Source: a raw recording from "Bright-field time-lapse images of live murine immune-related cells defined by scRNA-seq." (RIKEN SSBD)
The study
The depositors filmed single live mouse cells in bright field, then isolated each with an automated cell picker and profiled it by single-cell RNA sequencing, which gave its type. One set covers three cell lines (T cell, leukemia, hematopoietic progenitor); another covers primary blood CD4+ T, CD8+ T and B cells.

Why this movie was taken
It is one recording of many in a collection pairing live-cell images with sequencing-defined types, and was not chosen for any event. It shows one cell typed as the T cell line, imaged in a mixture of the three lines (inferred from the file name). Greyscale transmitted light, Nikon Ti2-E, 20x objective, one focal plane; brightness is optical contrast and depends on focus, with no reporter. 30 frames, 1 min apart, 0 to 29 min. Field 32 x 32 µm, enlarged 4x to 0.08 µm per pixel, so fine detail is interpolated; contrast is fixed. The crop appears re-centred on the cell in each frame (inferred), so travel across the dish cannot be read. No treatment is recorded; medium, temperature and substrate are unknown.
Question the movie can be used to ask: what do the cell's outline, size and internal texture look like over 29 minutes, and do they change?

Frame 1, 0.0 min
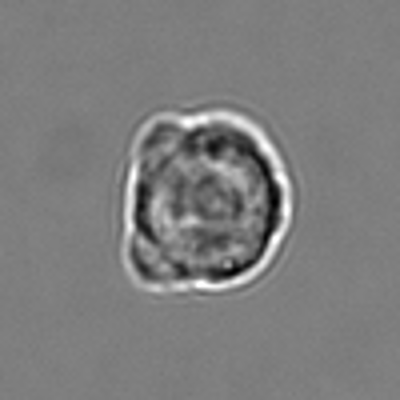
This is a single living mouse T-lineage cell, a proliferating line whose identity was assigned afterwards by sequencing. Cells of this kind usually have a large nucleus in a thin shell of cytoplasm holding mitochondria and vesicles. Beneath the membrane, an actomyosin cortex holds the cell round by tension. Where the cortex weakens or detaches, internal pressure pushes out a bleb; where actin polymerises against the membrane, a ruffle or lamellipodium forms. With no label or recorded treatment, the movie asks how much this surface and interior remodel unprompted over 29 minutes.

The cell is now intact and already asymmetric. It measures roughly 13 by 15 µm to the middle of its refractive rim, the long axis running through one of the lobes; this is large for a resting lymphocyte but plausible for a cycling line. Most of its margin is smoothly rounded, but one side carries two low, paler lobes at opposite corners, joined by a flatter stretch of edge. Dark boundaries set the lobes off from the main body, and they contain little coarse texture, so they are probably organelle-poor blebs or broad protrusions; one frame cannot say which, or whether they are growing. The rounded central region, with ring-like mottling, is probably the nucleus with nucleoli, though focus could produce similar rings. The sharp, continuous outline gives no sign of lysis or division.

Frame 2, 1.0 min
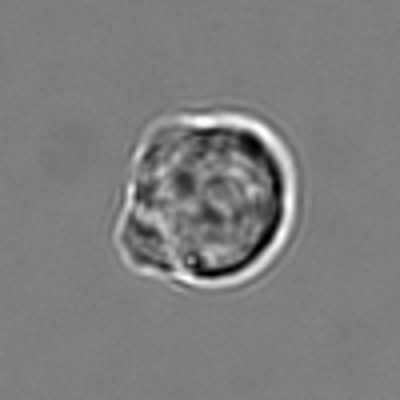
The cell is reshaping its surface within a minute, so the asymmetry seen at the start is active rather than a fixed shape. One lobe has become a distinct bulge, with indentations in the outline on both sides of its base. The other is blending into the body as the notch beside it flattens, and the opposite margin has lost its small angles to become a smooth arc. This probably reflects uneven cortical tension: the cortex rounds up most of the cell while membrane yields at the bulge. The bulge contains some texture, so bleb and actin-driven protrusion both remain possible. Longest width is still about 15 µm, which gives no sign of swelling.

A small refractile granule, perhaps a vesicle or lipid droplet, now lies about 3 µm closer to the bulge's base, if it is the same one. The outline fits a turn of the whole cell by only about 10° in the same direction, enough to carry the granule about 1 µm, so cytoplasmic flow or rolling out of the image plane probably moved it the rest of the way. Rolling or a focus shift could also rearrange the mottled interior.

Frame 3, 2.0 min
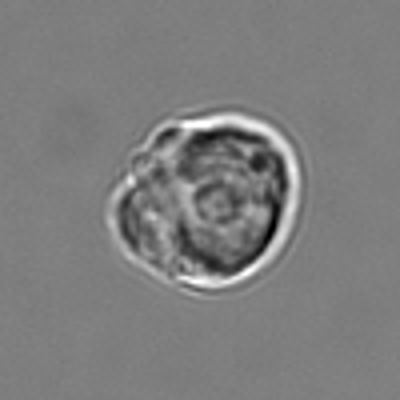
The cell is becoming more clearly two-part, as the bulge broadens into a wide cytoplasmic lobe beside the rounder main body. The notch at one side of its base has smoothed out while the one at the other side has sharpened into a deep cleft. The cell's longest width stays near 15 µm and its projected area barely changes, so it is redistributing its contents rather than enlarging. Granular contents now fill the lobe, so cytoplasm and probably organelles have moved into it. That weakens the earlier organelle-poor reading, although an older bleb can also fill this way. Probably the cortex squeezes the body while yielding on this side, with or without actin-driven extension.

Beyond the cleft, the formerly smooth margin has broken into small scallops 1–2 µm across, which could be small blebs or ruffles. In the body, a ring about 4 µm wide is clearer, perhaps a nucleolus within the nucleus, and a compact dark body lies near the smooth margin away from the lobe; rotation or focus could have revealed either. The refractile granule is no longer distinct, so its path cannot be followed.

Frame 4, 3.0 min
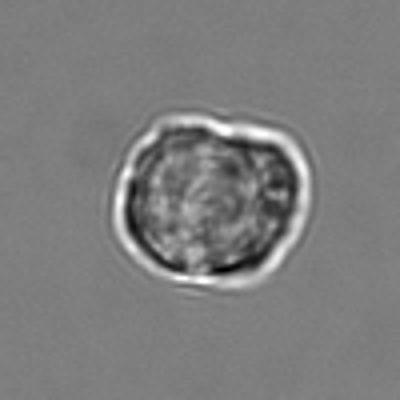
The cell has reversed its asymmetry within a minute. The lobe no longer stands apart: its dark boundary with the body is gone and that side is now a nearly continuous arc. On the opposite side, which was smooth, a broad cap bulges out, with a sharp notch at one end of its base and a shallow dent at the other. Retraction there and yielding here would fit cortical tension shifting around the cell, with cytoplasm displaced between the two sides. Rolling of the whole cell could look similar, and single-minute sampling cannot exclude it.

The cap holds coarse granules, probably mitochondria or vesicles, beside a rounder, finely mottled region about 10 µm across that is plausibly the nucleus. The small scallops have given way to one low shoulder, so they were short-lived. The ring is only faintly traceable, weakening its reading as a nucleolus. Longest width stays near 15.5 µm, so the cell has redistributed its contents without obvious swelling.

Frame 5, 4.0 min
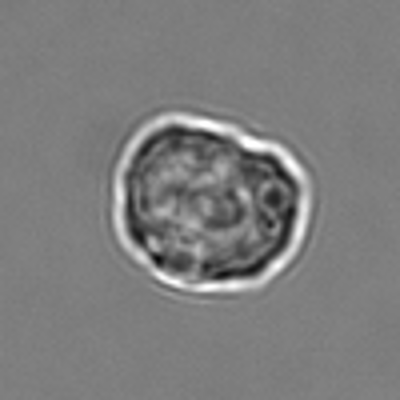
The cell keeps its cap but makes it smaller, while the rest of its surface goes on remodelling. The notch at the cap's base has moved roughly 2-3 µm along the margin toward the cap's tip, and the cap's shoulder there has pulled inward. The dent at the other end of the base has flattened. Probably the cortex is re-forming and contracting along one flank of the cap, though slight rolling could shift the notch too. The low shoulder beyond the notch has merged into a smooth arc, while a shallow new bulge with a small dent at its edge has appeared on the flank roughly opposite the notch.

Within the cap, the granules now resolve into a ringed, dark-centred body about 2.5 µm across and a smaller one beside it, plausibly vesicles or lipid droplets brought into focus. A curved, ring-like structure 3–4 µm wide is clear again in the body, partly restoring the nucleolus reading. Longest width stays near 15.5 µm, giving no sign of swelling.

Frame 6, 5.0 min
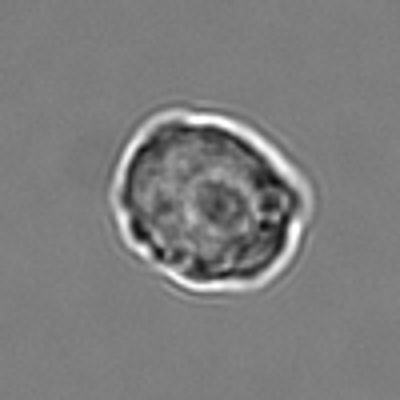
The cell is absorbing the cap back into its main outline, leaving a blunt corner where the cap was. The notch has filled outward while the shoulder beyond it pulled in, each by about 1 µm or less, so that flank is now a nearly straight edge running to the corner. Probably the cortex has tightened over the shoulder and cytoplasm has refilled the notch. The fainter rim at the corner could mean a thinner edge there or one slightly out of focus. On the opposite flank, the shallow bulge has also flattened, and several dark granules now lie just beneath the membrane.

Inside, the ringed body and its smaller neighbour have shifted less than 1 µm, so they behave as lasting organelles and argue against much rolling this minute. The nearby curved structure, still in place, now looks like a rounded, darker patch 4–4.5 µm across, which strengthens the nucleolus reading, though focus may have sharpened it. Longest width is about 16 µm, too little change to show swelling.

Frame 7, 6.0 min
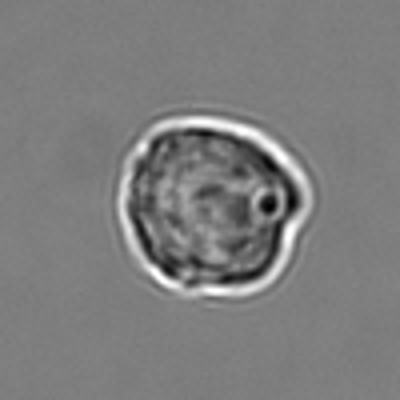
The cell has stopped absorbing the cap and is setting its remnant apart again as a short, blunt snout. The flank that had lost its dent has drawn inward by roughly 0.5–1 µm, making a fresh concavity at the snout's base, while the straight flank on the other side now bows slightly outward. Probably the cortex is contracting locally at this concavity, leaving the snout to project without much growth of its own. Elsewhere the bumpy, granule-lined flank has rounded into a smooth arc, ending in a tiny nick in the margin.

The ringed body stays put just inside the snout, now with a compact, very dark centre, so it is a persistent organelle, plausibly a lipid droplet or vesicle; a focus change could sharpen it. Its smaller neighbour is no longer distinct. The rounded central patch has broken into a crescent and separate smudges, which weakens the nucleolus reading. Longest width is about 15.5 µm, giving no sign of swelling.

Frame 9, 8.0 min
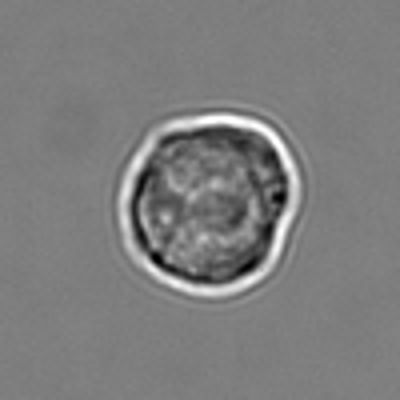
The cell is pulling the snout back into the body rather than extending it. The snout was already lower and blunter by 7 min, when the outline came closest to a circle. By 8 min its tip has drawn in by about 1 µm, the flank beside it has filled into a broad shoulder, and only a shallow concavity remains at its base. Between 6 and 8 min both the longest and the shortest widths fall by roughly 0.5 µm and the projected area by about 5%. The cell has probably evened out its cortical tension and may have become slightly taller; a single plane cannot distinguish this from a small loss of volume.

The ringed body held its place to 7 min, then its probable dark core appears smaller, ringless and only about 1 µm from the margin. Membrane retraction and an outward shift of the organelle contribute about equally to this approach; a focus change probably explains the lost ring. A rounded patch 4–5 µm wide is again visible centrally, keeping the nucleolus reading possible. A thin dark arc between it and the shoulder may mark the nuclear edge.

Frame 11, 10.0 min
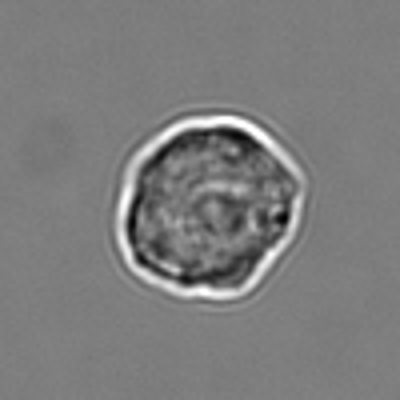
The cell briefly smooths its outline, then breaks symmetry again. By 9 min the concavity below the former snout has nearly filled and the adjoining shoulder is a smooth arc, leaving an almost notch-free oval about 13 by 15 µm. By 10 min that arc has tightened into a straighter edge ending in a small point, less than 1 µm beyond the earlier margin, so flank retraction probably does more than outgrowth to make it. Nearby, a low, pale lobe 4–5 µm wide has appeared, set off by a dark inner arc and a nick in the membrane. It is plausibly a young bleb lifting off the cortex, though a ruffle or focus could look similar.

The dark granule stays within about 1 µm of the margin while shifting 1–2 µm along it, with a fainter body again beside it, which fits cortical flow or slight rolling. The central patch persists, supporting a nucleolus, but the thin arc is gone, weakening my nuclear-edge reading. Longest width remains about 15 µm, without obvious swelling.

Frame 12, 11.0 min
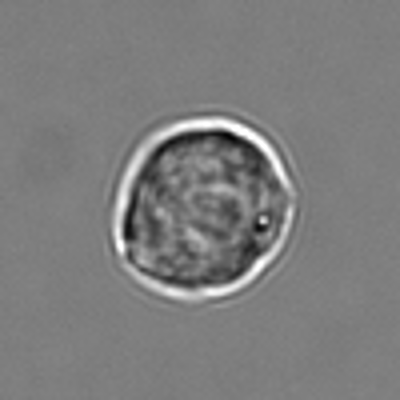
The cell is smoothing most of its surface again while a small clear zone forms beneath the remaining point. The pale lobe seen a minute ago has merged into a rounded arc, losing its nick and dark inner boundary. So brief a life fits a bleb recapped by contractile cortex, though a folding ruffle could vanish as quickly. Elsewhere, the lower flank has gained a small step in the margin where its dark inner rim stops abruptly, perhaps the edge of another shallow lobe.

The point persists, slightly blunter, and its neighbouring margin looks thin and faint. The probable same granule now sits about 2 µm from this membrane, roughly 1 µm deeper than before, leaving pale, texture-poor cytoplasm between. The membrane there has hardly moved, so the granule probably travelled inward, or the cell tilted, rather than the membrane lifting away. Its new bright centre probably reflects a focus change. The central patch stays in place, still compatible with a nucleolus, and longest width is about 14.5–15 µm, without swelling.

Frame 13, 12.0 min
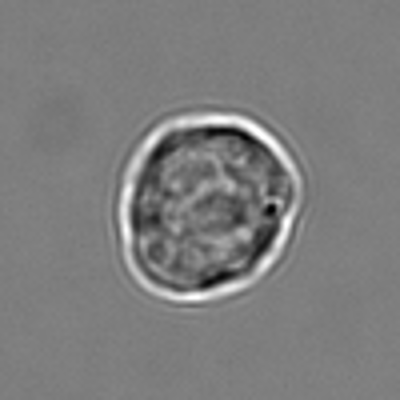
The cell is turning its small point into a low, rounded lobe, while the membrane at one end of the lobe's base draws inward. The lobe is about 4 µm wide and has a fresh concavity right beside the granule. Probably the cortex yields across the lobe and contracts at its base, with actin-driven growth a possible contributor. The outline also fits an in-plane turn of roughly 10°, so part of the lobe's change in position is rotation. The granule moves about 1.5 µm along the margin the same way, slightly further than the turn would carry it. It sits 1–1.5 µm from the indented membrane without having moved back outward, and its dark centre is back, which supports focus as the cause of the bright one.

Elsewhere, the step on the lower flank has smoothed away, so it was short-lived, while the side roughly opposite has become flatter and more angular.

The central patch persists, but a branching pale band now separates it from a second rounded area of similar size. These could be two nucleoli or folds of the nucleus. Longest width remains about 15 µm, without obvious swelling.

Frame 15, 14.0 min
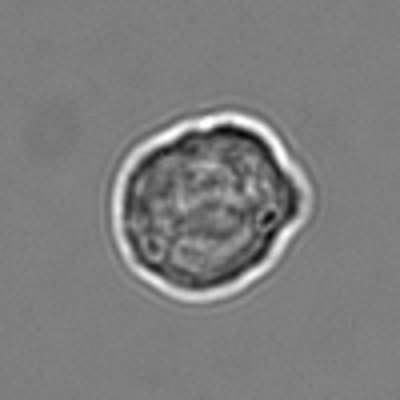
The cell first pushes its low lobe out into a distinct knob, then turns and partly remodels it. At 13 min the lobe projects with a dip on each side of its base and grey cytoplasm inside. Between 13 and 14 min the whole cell turns clockwise by about 20° in the image plane: outline, interior texture and organelles on opposite sides all shift together. Much of the lobe's change in position is therefore rotation. Beyond that turn, the lobe has become a blunter point with a pale edge, underlain by a continuous dark band. This probably reflects cortex yielding, then re-forming beneath the membrane, although actin-driven extension remains possible and focus could create the band. One flank beyond the lobe has become flatter and scalloped.

Two dark bodies at the lobe's base at 13 min become an elongated, pale-ringed one by 14 min. A second ringed body, about 2 µm wide, lies near the opposite margin, probably the dark spot visible there at 13 min, carried about 2.4 µm by the turn.

The central patch persists, consistent with a nucleolus. Longest width is 15.5–16 µm, mainly through the lobe and opposite margin, without clear swelling.

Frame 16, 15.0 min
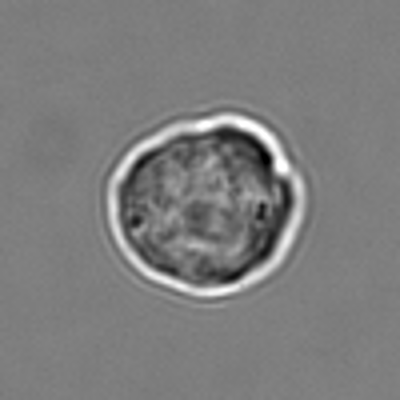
The cell is spreading its pointed lobe into a broad, low swelling along the same flank instead of simply retracting it. The tip has drawn in by about 0.5 µm while the concavity on one side of its base has filled outward, and a sharp notch now marks the opposite end. Probably cytoplasm is flowing sideways beneath yielding membrane while contractile cortex pinches the notch, though a folding ruffle could look similar. The rest of the outline changes little, and longest width stays near 16 µm, without swelling.

The elongated body beside the lobe shifts less than 1 µm and now resolves into two joined dark spots, so it may be the earlier pair in contact. The probable same ringed body on the far side moves about 2.5 µm along the margin. The two do not move as one turn in the image plane, so tilting or independent organelle transport is more likely.

The central patch persists, but the second rounded area has faded, weakening the two-nucleoli reading unless focus hid it.

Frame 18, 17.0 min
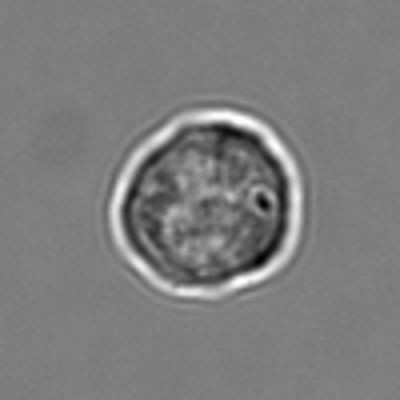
The cell is rounding up again, absorbing the swelling that had spread along its flank. By 16 min the sharp notch at the swelling's base has filled and that flank is one smooth arc. Longest width changes by only about 0.2 µm while the shorter axis grows by about 0.3 µm, so contractile cortex has probably evened out tension and redistributed cytoplasm without obvious volume loss. From 16 to 17 min the cell also turns counterclockwise by about 13°, carrying outline, interior texture and the paired spots together. The shallow concavity on the opposite lower flank at 16 min has gone by 17 min, when a blunt shoulder and a small dent mark other parts of the margin; some of this is the turn rather than new remodelling.

The paired dark spots shift about 1 µm each minute, the second time with the turn, and now appear as one oval core in a pale ring about 2 µm wide. Overlap, fusion or sharper focus could explain this, so the earlier two-body reading is uncertain. The far-side ringed body blurs and then is lost, which fits tilting or different focal heights. The central patch has dissolved into mottling, leaving the nucleolus reading weaker for now.

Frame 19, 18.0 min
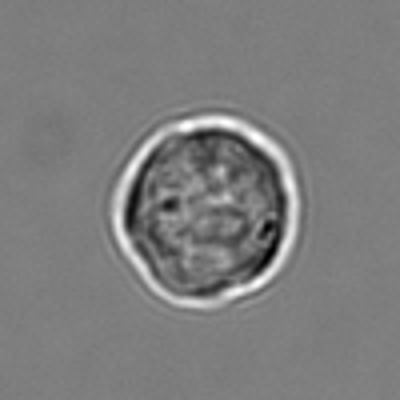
The cell stays nearly round while redistributing its contents, so this minute is more about the interior than the outline. The longest width holds near 15 µm, but the lower pole rounds out slightly and the adjoining lower flank flattens. Along that flank, the dark rim stops abruptly and a thin pale strip lies beneath the membrane, as it already did a minute ago. This could be a shallow lobe over re-forming cortex, though a tilted edge could look similar.

The ringed body moves about 1.5–2 µm along the margin, and its core again shows two joined parts, now tilted the other way. That favours a touching pair over fusion. It probably tumbled in moving cytoplasm or with slight cell rocking. A compact dark spot, roughly 1 µm wide, appears across the cell, perhaps the lost far-side body returning to focus, although it lies further inside.

Centrally, a dark-rimmed oval about 3 by 4.5 µm emerges from the mottling. It partly restores the nucleolus reading, but its pale interior also fits a nuclear fold.

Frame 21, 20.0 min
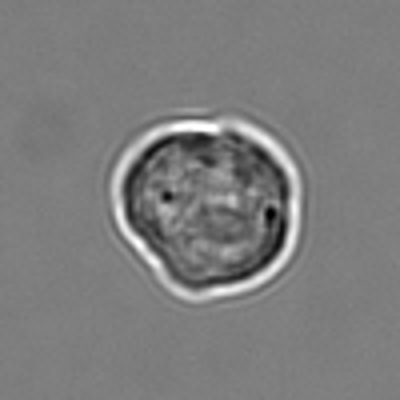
The cell has broken its near-round symmetry again, apparently through several small contractions instead of one large protrusion. By 19 min its outline is angular, with a low bulge at the upper pole, a notch beside the ringed body and a dent on the lower flank. By 20 min the bulge has subsided to a small nick and the notch has filled, but the dent has broadened into a concavity ending in a blunt corner. Longest width rises to about 16 µm, then returns to 15 µm, without obvious swelling. Probably cortical contraction relaxes at one site while persisting at another. The dark rim along the concave flank is now continuous, fitting cortex re-forming beneath the former pale strip, though tilt could look similar.

The ringed body swings back by nearly 2 µm along the margin by 19 min, undoing its previous shift, then largely stays; its two parts now look like one core with a short tail. The interior texture does not turn with it, so it probably moved in local cytoplasmic flow. The dark spot across the cell moves under 1 µm, blurs and sharpens, so it is probably a lasting organelle changing focal height. The central oval has become a filled patch, favouring a nucleolus over a fold.

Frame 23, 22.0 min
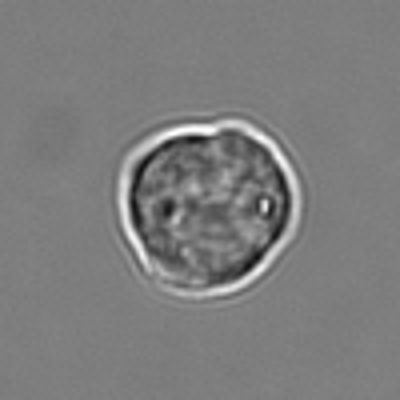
The cell fills in its concave flank and rounds up, then begins to yield again near the same place. By 21 min the concavity is a nearly smooth arc, so local contraction has probably relaxed and cytoplasm has refilled it. By 22 min a notch has reappeared there, and the adjoining lower pole has lost its dark rim over a pale strip. That fits a shallow bleb lifting off the cortex, though tilt could look similar. The upper nick outlasts this cycle and now borders a small grey-filled lobe 2–3 µm wide, perhaps a lasting weak point or membrane fold. Longest width falls slightly, from about 15 to 14.5 µm, without clear volume change.

The ringed body moves little by 21 min, when it appears as two faint spots, again favouring a pair, then about 1 µm by 22 min. The opposite dark spot shifts 1–1.5 µm the same way around the cell, so a slight turn probably contributes. The pair's bright core at 22 min probably reflects a change in its focal height. The central patch blurs, leaving the nucleolus reading open.

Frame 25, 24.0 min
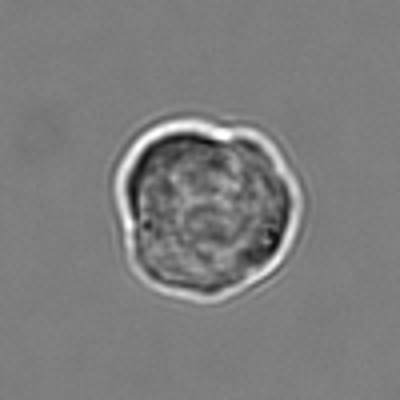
The cell smooths several recent folds, then breaks its outline into fresh lobes, so contraction and yielding keep switching places. By 23 min the lower notch and pale strip have gone, with dark rim largely restored, fitting cortex reassembling beneath a small bleb. The body looks squarish, with the flank below the ringed body flattened. The upper nick does not disappear: at 23 min it is a shallow dip, and by 24 min it has deepened again at almost the same place, now bounding a lobe about 4–5 µm wide with a second dent at its far side. It is therefore better read as one lasting fold whose depth varies, perhaps with local cortical tension. A new notch indents the opposite flank, and the lower pole ends in a blunt point. Longest width is about 15 µm, without clear swelling.

The ringed body moves about 2 µm along the margin, then about 1.5 µm outward, ending beside the membrane as an irregular dark cluster, through tumbling or focus. The opposite spot later moves nearly 2 µm toward its new notch. The outline fits a slight clockwise turn by 23 min, but the two paths do not fit one in-plane turn, so tilt or cytoplasmic flow also contributes. Curved bands reappear centrally, leaving nucleolus or nuclear fold open.

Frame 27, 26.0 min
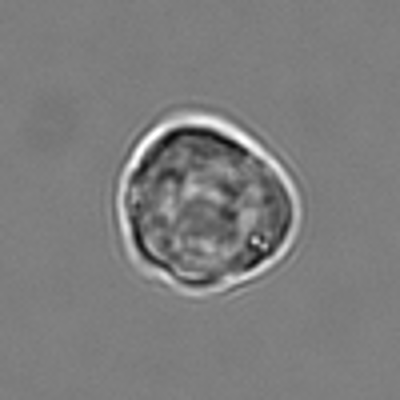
The cell draws its scalloped surface into a smoother, more angular outline, while keeping one small protrusion at its lower pole. At 25 min the upper fold is already shallower and the lobe beside it flatter. By 26 min both are gone, leaving a nearly straight flank and a blunt corner, which fits contractile cortex tightening across the lobe. The notch on the opposite flank also fills. Meanwhile a new notch forms beside the lower pole at 25 min and persists as a step, setting off a lobe about 4 µm wide, plausibly a shallow bleb. By 26 min longest width has dipped by about 0.4 µm and projected area by about 6%, so the cell is more compact in this plane; greater height or a focus change could produce that without volume loss.

The ringed body shifts less than 1 µm and now shows two bright cores, again favouring a touching pair; the brightness probably reflects focus. The opposite dark spot moves inward, then probably back to the margin, so its approach to the notch was not lasting. The central patch fills in and persists, favouring a nucleolus, though the coarser surrounding mottling suggests changed focus or tilt.

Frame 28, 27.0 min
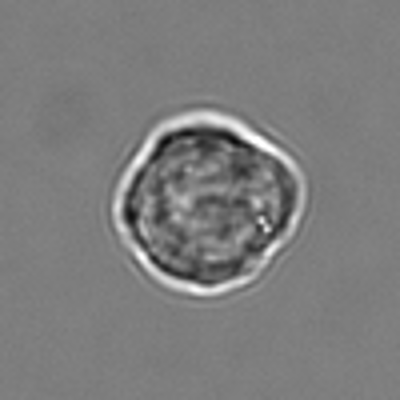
The cell erases the step beside its lower pole and sets off a broad lobe on the side nearest the ringed pair. The former step is now a smooth arc with a continuous dark rim, which fits cortex tightening across the shallow bleb. Meanwhile the straight upper flank has bowed slightly inward and a sharper indentation has appeared below the pair. The blunt corner between them therefore projects as a rounded, grey-filled lobe, probably through contraction on both sides plus some outward yielding. Longest width recovers by about 0.8 µm, mainly across this lobe, while projected area rises only about 4%, so this is chiefly reshaping.

The pair, still two bright cores, moves about 1.5 µm along the margin. The outline, the interior texture and the pair all shift about 15° counterclockwise, so the whole cell has turned in the image plane alongside true reshaping. The pair's own axis tilts the opposite way, so it probably also tumbled in cytoplasm. The opposite spot now merges with the rim and is uncertain. The central patch breaks into bands, again leaving nucleolus or focus-dependent nuclear texture open.

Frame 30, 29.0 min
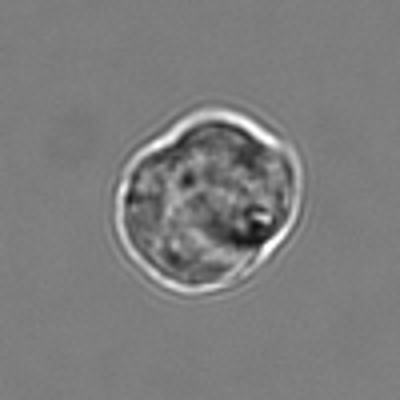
The cell ends the movie still reshaping, trading one lobe for another. By 28 min the indentation below the ringed pair sharpens into a notch, while dips form on either side of the upper pole. By 29 min the notch has opened into a nearly straight edge, the lobe beside the pair has drawn into a smoother arc, and the upper pole stands out as a dome about 8 µm wide. Probably cortical contraction relaxes at the notch and persists around the dome. Thin parallel lines along the straightened edge could be folded membrane or a shallow bleb.

The pair moves nearly 2 µm toward the notch, then back, fitting local cytoplasmic flow or rocking. It now lies in a dark cluster, through organelle crowding or altered focus. Central texture still cannot settle the nucleolus question.

Longest width remains about 15 µm. Across 29 minutes, the cell repeatedly remodels its surface and contents without clear swelling, lysis, division or a lasting polarised shape.

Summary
A T-lineage cell's shape reflects a balance between contractile actomyosin cortex, internal pressure and local actin growth. Here that balance kept shifting. The cell began with two low lobes (0 min), gathered cytoplasm into one broad lobe (2 min), then bulged on the opposite side as a granule-filled cap (3 min). It absorbed the cap to a blunt corner (5 min) and snout (6 min), was nearly round at 7 min and a smooth oval by 9 min. A second cycle took a small point (10 min) through a lobe (12 min), a knob (13 min) and a spread swelling (15 min), back to a near-round outline (16–18 min). Later remodelling was mostly shallower: a concave flank at 20 min, an upper fold lasting from 20 to 25 min, scallops at 24 min and an upper dome at 29 min.

Contraction at some sites with yielding at others is the likely cause. The whole cell also turned in the image plane, by about 20° at 13–14 min, 13° at 16–17 min and 15° at 26–27 min, which accounts for part of the apparent change. It stayed intact and did not divide.

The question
The movie answers this partly. The outline clearly changes: two lobes at 0 min, a blunt corner at 5 min, a low lobe at 12 min, a concave flank at 20 min and a dome at 29 min. Size does not trend: measured to mid-rim, longest width starts near 15.3 µm, stays within 14–15.6 µm and ends near 15.0 µm. Projected area wanders between about 143 and 161 µm², starting and ending near 147. Another cell of this line stayed round in the same assay, its area varying by only about 1% against 3.4% here, so these fluctuations exceed measurement noise; one focal plane still cannot separate volume from flattening or tilt. Two further cells of the line reshaped as this one did. Internal texture fluctuates without a lasting direction: a central patch comes and goes, and contrast is strongest at both the start and the end. Focus and rotation prevent a clear reading of that change.

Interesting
1. A ringed body, often resolving into two spots, probably persists on one side from 4 to 29 min, staying within a sector of about 45–50° while moving up to 2 µm in a minute. Its core is mostly dark to 20 min and mostly bright from 22 min, suggesting that it changed focal height. It could be touching lipid droplets or vesicles. I am fairly confident of its persistence, but not of its identity. Lipid-droplet and lysosome dyes with z-stacks would test it.

2. The cap, snout, lobe and knob (3–15 min) arise near this body, suggesting a weak or polarised cortical region. Endo-lysosomes gather at the uropod of polarised T cells (PMC13503823), so a transient rear-like pole is another possibility. Confidence is low, because later protrusions also form elsewhere and the cell turns. Surface fiducials with labelled myosin and centrosome could show whether the site is fixed.

3. Pale lobes lose their inner boundary or regain a dark rim within about a minute (10–11 and 22–23 min). Blebs typically expand for 10–30 s and retract over 1–2 min (PMC4632591), so these could be blebs recapped by cortex, while the cap and knob, lasting several minutes, fit a simple bleb less well. Confidence is moderate to low, since ruffles or tilt could look similar and sampling is slow. Imaging membrane and F-actin every few seconds, with and without myosin or Arp2/3 inhibition, would help; in primary T cells, partial Arp3 loss disrupts lamellipodia and favours blebbing (PMC7028084).

